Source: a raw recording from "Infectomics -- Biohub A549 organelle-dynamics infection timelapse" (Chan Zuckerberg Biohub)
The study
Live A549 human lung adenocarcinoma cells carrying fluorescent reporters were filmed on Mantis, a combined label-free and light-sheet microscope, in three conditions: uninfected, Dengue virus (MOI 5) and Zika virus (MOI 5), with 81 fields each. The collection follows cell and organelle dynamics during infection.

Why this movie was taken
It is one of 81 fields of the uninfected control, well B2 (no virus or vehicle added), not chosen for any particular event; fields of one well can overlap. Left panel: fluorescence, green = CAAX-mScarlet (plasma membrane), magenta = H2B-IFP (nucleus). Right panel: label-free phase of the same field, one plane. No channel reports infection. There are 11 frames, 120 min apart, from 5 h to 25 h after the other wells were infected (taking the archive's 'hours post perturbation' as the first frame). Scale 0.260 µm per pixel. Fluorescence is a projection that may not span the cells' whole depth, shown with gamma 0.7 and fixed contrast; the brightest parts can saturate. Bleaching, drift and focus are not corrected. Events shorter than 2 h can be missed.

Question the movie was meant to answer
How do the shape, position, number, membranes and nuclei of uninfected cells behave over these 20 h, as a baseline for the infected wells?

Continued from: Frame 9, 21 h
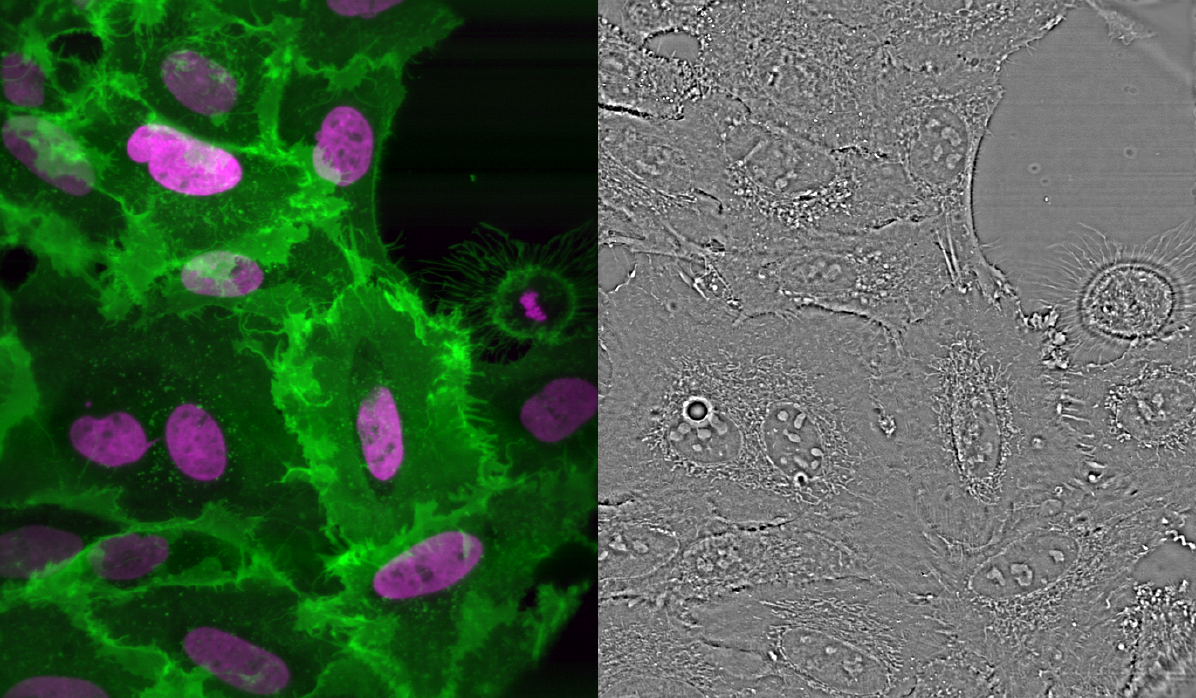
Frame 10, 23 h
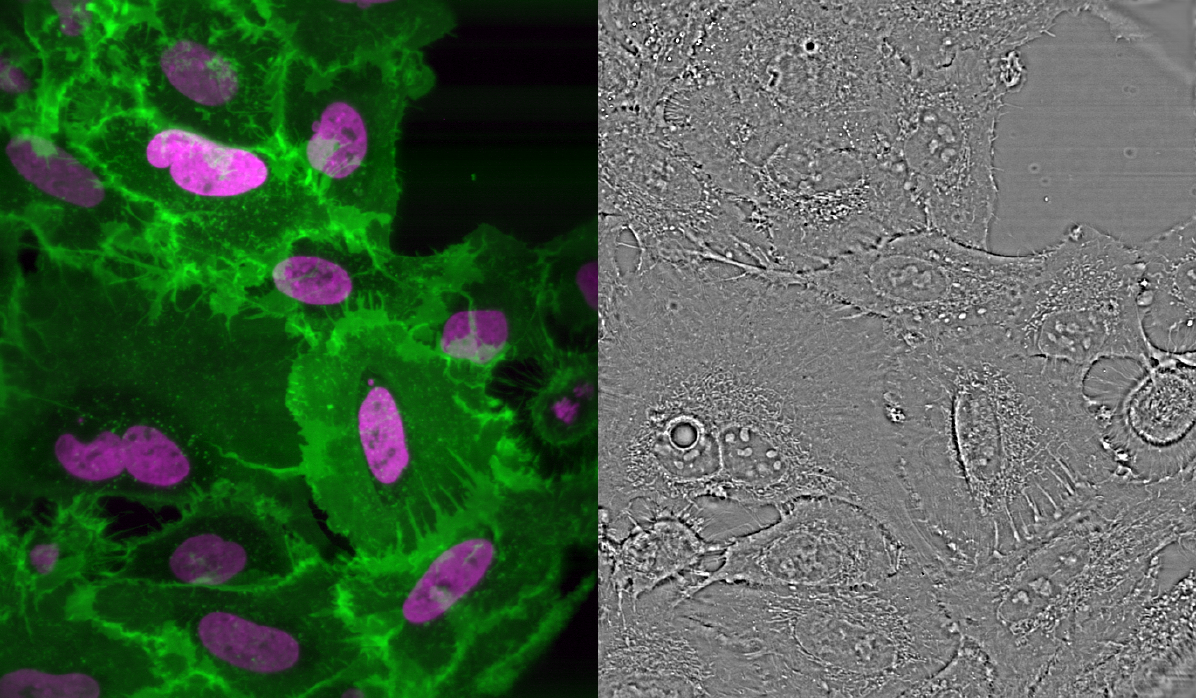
The mitotic cell across the gap has divided and its daughters are already respreading. Two interphase-like nuclei now flank its former position, and the nearer daughter has flattened into the space and joined its neighbours along the free margin. This is the best-supported division here, because its condensed chromatin was seen at 21 h. The cell just below has apparently entered mitosis in turn: its oval nucleus is replaced by a compact, irregular H2B mass in a rounded body with retraction fibres. A smaller, separate H2B cluster beside the main mass may be chromosomes not yet aligned.

The bridged daughters' nuclei now abut with no CAAX border between them, strengthening the case for a binucleate cell. The bridge can no longer be followed, and the swelling refractile body indents one nucleus more deeply.

The migrating elongated cell's nucleus has advanced well toward the gap, its front spreading between the upper cell and the new daughter. The bright-nucleus cell's crowded folds have flattened, and its micronucleus-like body is visible again, so it was probably only hidden. At lower left, a cell has contracted around a much smaller nucleus, opening a hole. That nucleus is as compact as those of the two small cells at 5 h, so the cell has probably just divided, with its sister out of view beyond the field edge.

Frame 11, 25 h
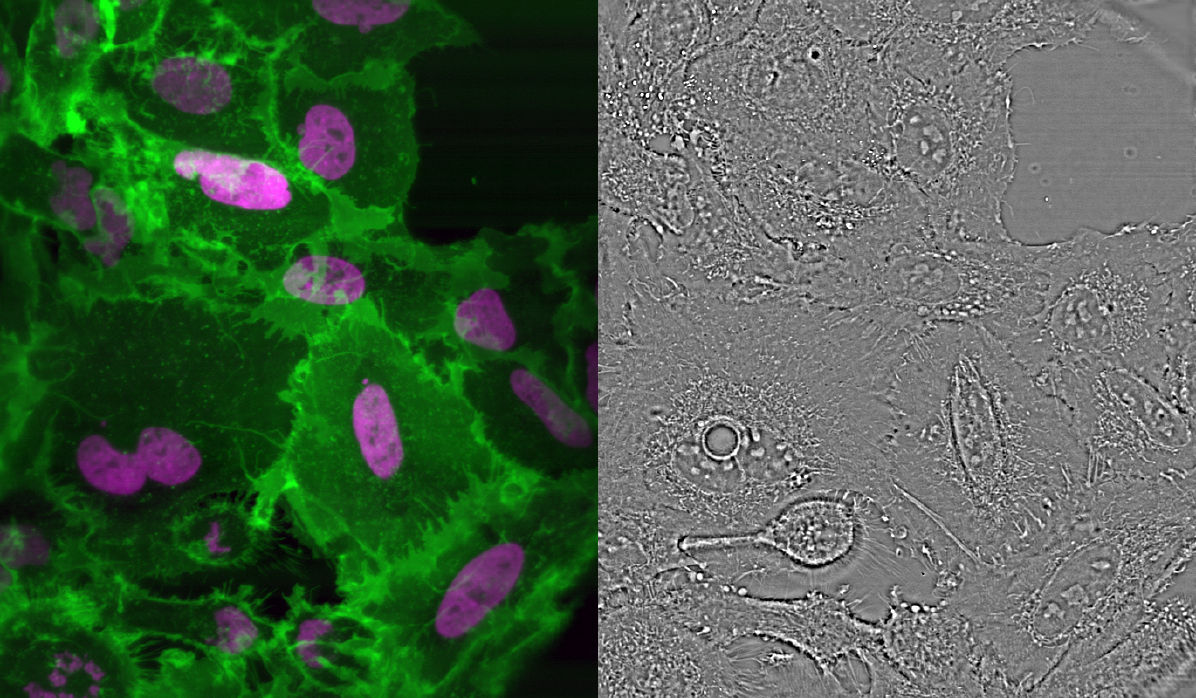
Several cells are at or near mitosis in the last two hours, so this uninfected sheet is still proliferating. The cell below the binucleate cell, probably the old dim-nucleus cell, has rounded up with a small, irregular condensed H2B mass. It keeps one thick process and retraction fibres, while openings surround its withdrawn body. At lower left, another cell's oval nucleus has become H2B clumps, probably prometaphase. Just below the round cell, one large nucleus is replaced by two smaller ones, as is a dim nucleus at the far left, so both cells have probably divided. The cell rounded at 23 h has respread with an interphase nucleus, consistent with completed division, although its sister cannot be assigned confidently.

The binucleate cell keeps its abutting nuclei within one undivided, spread cytoplasm, supporting failed cytokinesis. The refractile body beside them has swollen to about 7–8 µm and bends one nucleus into a crescent. The faint H2B speck near it has accompanied the same nucleus since 9 h, before the bridge was lost, so it is probably a micronucleus and not a remnant of that bridge. The bright nucleus's satellite persists. The migrating cell's nucleus has nearly stopped, while its border fans out over its neighbours.

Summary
These uninfected A549 cells work as a motile, dividing, loosely attached sheet. Each cell pushes out protrusions, pulls in other edges and takes up ground that its neighbours leave, so openings form and refill within hours. The margin alternated between smooth, concave edges, probably under tension, and ruffles or spiky retraction. The notched-nucleus cell advanced its nucleus until about 13 h and then retreated to 19 h while others moved in. Bare substrate shrank from about a fifth of the field at 5 h to under a tenth by 25 h.

A probable division by 7 h left two daughters joined by an H2B thread, already continuous at 9 h (about 14 µm) and still present at 19 h (nearly 40 µm), with a midbody-like body on or close to it. By 21 h the border between them had gone, their nuclei had come together and only a short thread remained; by 23 h the nuclei abutted, probably in one binucleate cell. Another division is inferred by 17 h. Mitosis was caught directly at 21 h, its daughters had respread by 23 h, and further cells were at or near mitosis at 23–25 h.

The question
The movie answers it partly. It shows clearly that uninfected cells change shape and exchange positions (5, 11, 15 and 25 h), that edges ruffle and leave retraction fibres, and that interphase nuclei stay mostly smooth and oval with visible nucleoli, though one is deeply notched and nearly two-lobed at 11–13 h. Cell number rises locally through division, best shown at 21–23 h. Rounding, withdrawn edges, temporary holes, a chromatin bridge, chromatin tags, micronucleus-like bodies and a large vacuole-like body all occur without virus, so none alone indicates infection.

Rates are not settled: cells cross the field edges, mitoses fall between frames, and one field cannot represent the well. The late cluster of mitoses may be chance; two other fields of the same well show only scattered mitoses and no comparable late cluster. No clear cell death was seen.

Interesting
1. A chromatin bridge preceded apparent cell fusion. A phase-dense body on the thread at the cell border, seen from 9 to 19 h, is probably the midbody, so the daughters may never have completed abscission and cytokinesis reversed some 14 h after the pair appeared. Furrow regression is a known outcome of unresolved bridges (PMC8699595). I am confident of the bridge and moderately confident of the midbody and the binucleate outcome. Filming every 5–10 min in three dimensions with midbody and tubulin markers, or photobleaching cytoplasmic dye in one half, would test it.

2. A round, refractile body appears beside one of the bridged daughters' nuclei at 13–15 h, before the cells merge, and swells from about 1.5 µm at 15 h to 4 µm at 21 h and 7–8 µm at 25 h. The nucleus is dented by 21 h and crescent-shaped by 25 h. It could be a swollen endolysosome or macropinosome; it starts dark where nucleoli are bright, which makes a lipid droplet less likely but, in one focal plane, does not exclude it. I am confident of its growth but not its identity. LysoTracker, a lipid dye and fluorescent dextran would separate these.

3. The bright nucleus's small H2B body is seen at 5 h and still at 25 h, despite being hidden at times. It passed from the lower to the upper end of the nucleus between 13 and 17 h with a gap between them, so it is probably a stable, separate micronucleus, though a thin attachment or nuclear rotation is possible. A second speck follows one bridged daughter from 9 h. Lamin, cGAS and DNA imaging in three dimensions would show whether their envelopes have ruptured, which matters when reading innate immune responses in infected wells.

